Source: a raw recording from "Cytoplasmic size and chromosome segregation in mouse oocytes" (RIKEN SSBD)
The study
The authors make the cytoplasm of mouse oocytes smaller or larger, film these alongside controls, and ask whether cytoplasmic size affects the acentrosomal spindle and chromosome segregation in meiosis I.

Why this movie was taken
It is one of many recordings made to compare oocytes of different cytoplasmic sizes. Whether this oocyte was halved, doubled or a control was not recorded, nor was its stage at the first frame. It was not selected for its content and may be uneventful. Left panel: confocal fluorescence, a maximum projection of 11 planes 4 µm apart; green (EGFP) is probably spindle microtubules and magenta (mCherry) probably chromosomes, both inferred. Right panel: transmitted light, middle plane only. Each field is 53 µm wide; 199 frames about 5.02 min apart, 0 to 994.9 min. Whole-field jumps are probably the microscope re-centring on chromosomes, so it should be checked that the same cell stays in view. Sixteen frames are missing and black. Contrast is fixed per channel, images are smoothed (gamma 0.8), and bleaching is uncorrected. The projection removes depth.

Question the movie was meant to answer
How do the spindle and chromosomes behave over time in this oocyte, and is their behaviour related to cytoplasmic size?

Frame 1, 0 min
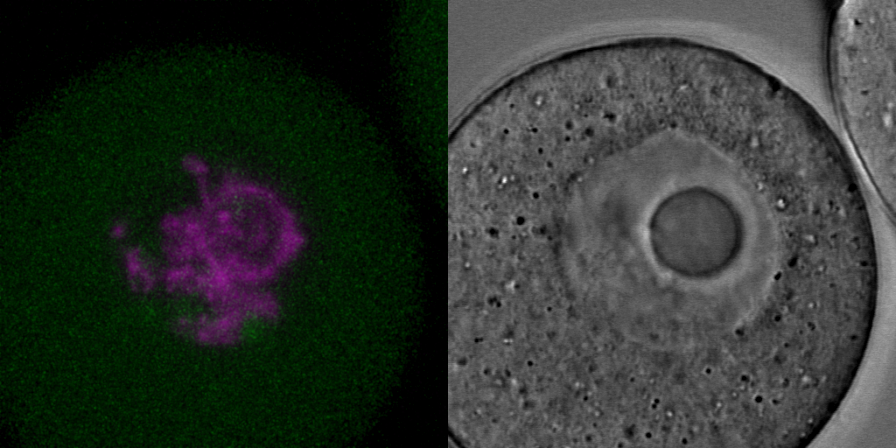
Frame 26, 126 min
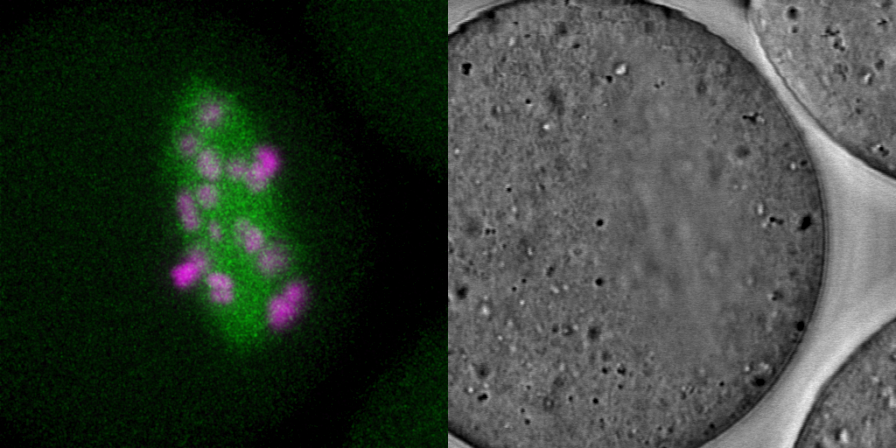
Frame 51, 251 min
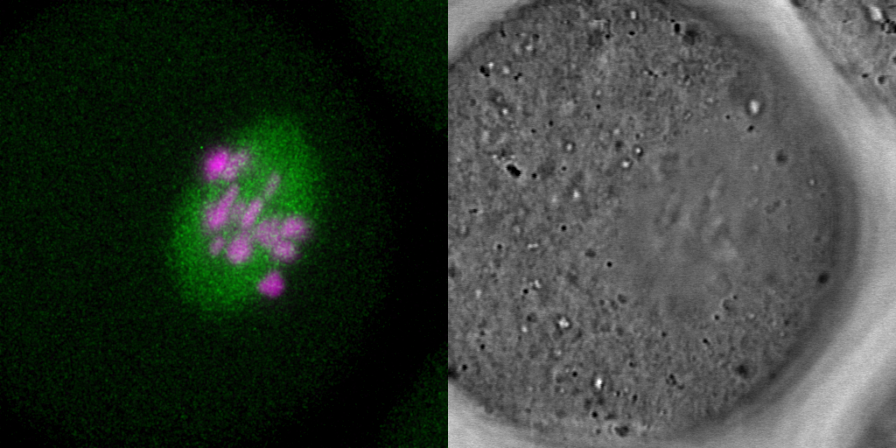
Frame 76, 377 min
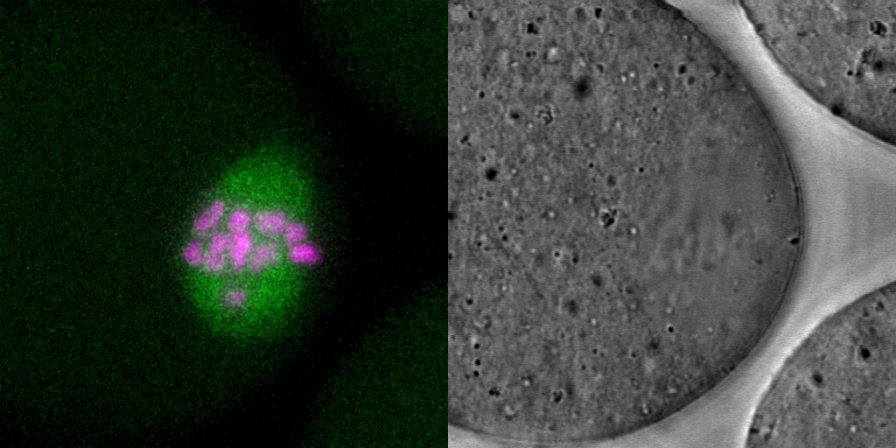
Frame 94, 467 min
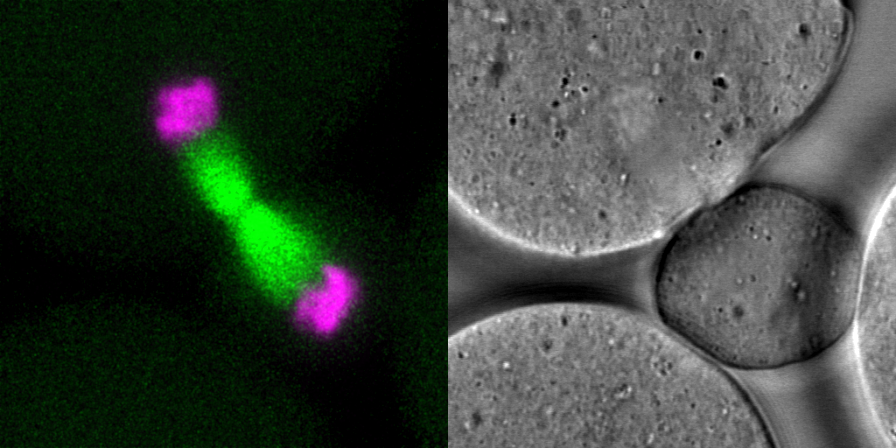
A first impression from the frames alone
Spindle elongates within about 45-75 min of envelope breakdown while bivalents still lie along its whole length. Seen: the envelope is gone by 10 min. An elongated array carries scattered chromosomes at 55 min, and it is 31-33 µm long by about 80-85 min. At 80-111 min bodies line both edges from end to end, and a mid-spindle band forms only between about 126 and 191 min. Established: mouse oocytes usually keep a ball-like microtubule array for much longer, and chromosomes tend to form an equatorial belt around it before or during elongation. Here elongation seems to come before the belt, so early congression would have to be done on an already long spindle. Inference: small cytoplasm, concentrated MTOCs or bipolarity factors, or an effect of the expressed microtubule label could advance bipolarisation. The unstable alignment at 271-377 min could follow from it.

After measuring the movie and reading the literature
Egg spindle stretches before chromosomes gather mid-spindle
In this mouse egg, and in two of three others filmed in the same study, the first spindle became long within about an hour or so of the nucleus breaking down while chromosomes were still strewn along it; why is not known.

Not testable here: three-dimensional shape and chromosome position, label dose, MTOC or motor markers, and cell condition. Cause and mechanism are therefore inference.

In the usual account, microtubules form a ball, bivalents gather in a belt around its future equator, and the ball then lengthens (PMC12457643). In this oocyte the envelope goes between frames 2 and 3. The projected spindle passes aspect ratio 1.5 at +33 min and reaches 31 µm and 2.75 at +73 min, stable across nine thresholds. Bivalents then span 93-100% of its length, close to evenly but slightly centre-weighted. They gather into a band only at +148 min. The first reader's observation is confirmed.

Elongated and scattered frames occur in 3 of 4 oocytes: main (+48 to +133 min), L16 (+51 to +90) and L24 (+62 to +171), and in none of L22. L22 keeps a near-sphere with chromosomes around its rim and elongates at +131 min, so the measurement finds both outcomes. Several results limit the claim. L22 too elongates slightly before its band and later shortens, so shortening is 4 of 4 and not particular to this route. Axial spread alone is high in L22's sphere, so it must be read with aspect ratio. At first elongation in the main cell the spots were rather central and spread afterwards.

Size does not sort the cells: L16 and L22 have similar fitted diameters (58 and 57 µm) but different routes, and L24, too large for the field, has the longest scatter. Yet the smallest cell is earliest, and four cells of unrecorded condition cannot exclude a size effect. The link to later unstable alignment is untested; L16's later spread could fit it or be a change of view.

Projection could not turn a ball into a 31 µm spindle or place a compact belt along its full axis. It could exaggerate the later shortening and some later spread. Black frames (L24, 41-44) blur one onset time.

I favour, at about 50%, cell-to-cell variation towards strong early microtubule elongation under shared injection and micromanipulation. Label dose and asymmetric early nucleation are live, overlapping rivals.

The phenotype is known: slight HSET overexpression gives bipolarity at 1 h 19 min, 36 µm spindles, pole-to-pole scatter and later shortening (PMC5797964). What remains new is only its presence in 3 of 4 labelled oocytes without a known motor manipulation. All 3 later form a band; I saw anaphase in the 2 followed that far (main in the supplied sheets, L24). The source paper could not be opened; its abstract does not report this, and Figure 1C may plot it.

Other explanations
1. Small cytoplasm concentrates MTOCs or bipolarity factors. For: 2 of 3 small cells are early, and the smallest is first. Against: 1 large cell does it and 1 small cell does not. Sole cause about 10%; modifier about 25%. Conditions unrecorded: not decisive.
2. Label expression stabilises microtubules. For: related papers of the laboratory inject EGFP-Map4 (PMC12457643), and microtubule density is reported to set timing (PMC6168266). Against: labelled controls in PMC12457643 start as spheres. About 30%, overlapping the favoured inference; untested, since contrast is set per movie.
3. Asymmetric nucleation or cell deformation gives the array an early axis. For: green grows mainly at the upper end in frames 8-13; L16 is pear-shaped at NEBD. Against: L22 is deformed too and forms a ball. About 20%, overlapping.
4. Projection, tilt or segmentation. Cannot make a ball 31 µm long or spread a compact belt along the whole long axis; about 3% for the core. It can exaggerate the later shortening (about 20%), and makes some later spread ambiguous.
5. Early scatter causes the unstable alignment at 271-377 min. Not tested. L22 mostly keeps sd/L 0.09-0.15 after its band; L16 rises to 0.19-0.28 at 190-244 min of film, which would fit the link, but AR falls then and the spindle may be turning towards the viewer. Cannot tell.

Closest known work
Nearest: PMC5797964 (opened). Slight HSET overexpression: bipolar at 1 h 19 min vs 4 h 3 min in controls, ball skipped, 36 µm spindle at NEBD+1h30, chromosomes scattered from pole to pole, later shortening. It also notes that polar chromosomes occur occasionally in unmanipulated oocytes. Same: timing, length, scatter, shortening. Left as new: only that 3 of 4 oocytes here show it without a known motor manipulation, though all are labelled and at least some probably micromanipulated.
PMC7253481 (opened): added Prc1 accelerates bipolarisation; MI spindle formation 4-6 h; it scores AR >1.2 kept for 1 h.
PMC6168266 (opened): Plk4 excess, elongation about 45 min earlier; controls 3-4 h.
PMC12457643 (opened): normal order of sphere, belt, elongation.
PMC12214816 (opened): MPS1 loss delays bipolarisation; aspect-ratio time courses exist but figures not seen.
PMC5716262 (Lane & Jones 2017, reduced volume): not open.

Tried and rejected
A check segmentation returned nothing; replaced by a check. A check crashed because L22 has no frame that is both elongated and scattered; rerun in a check. Circle fits for L24 failed, so no diameter is claimed. Spot counts fall when bivalents merge in the plate, so pixel sd/L was used too. Label brightness between movies rejected (contrast set per movie). Changed on review: shortening is no longer presented as special to early elongation (4 of 4, L22 included); 'reach anaphase' limited to the 2 cells seen; favoured cause lowered from 65% to 50% and the novel case from 0.25 to 0.15.

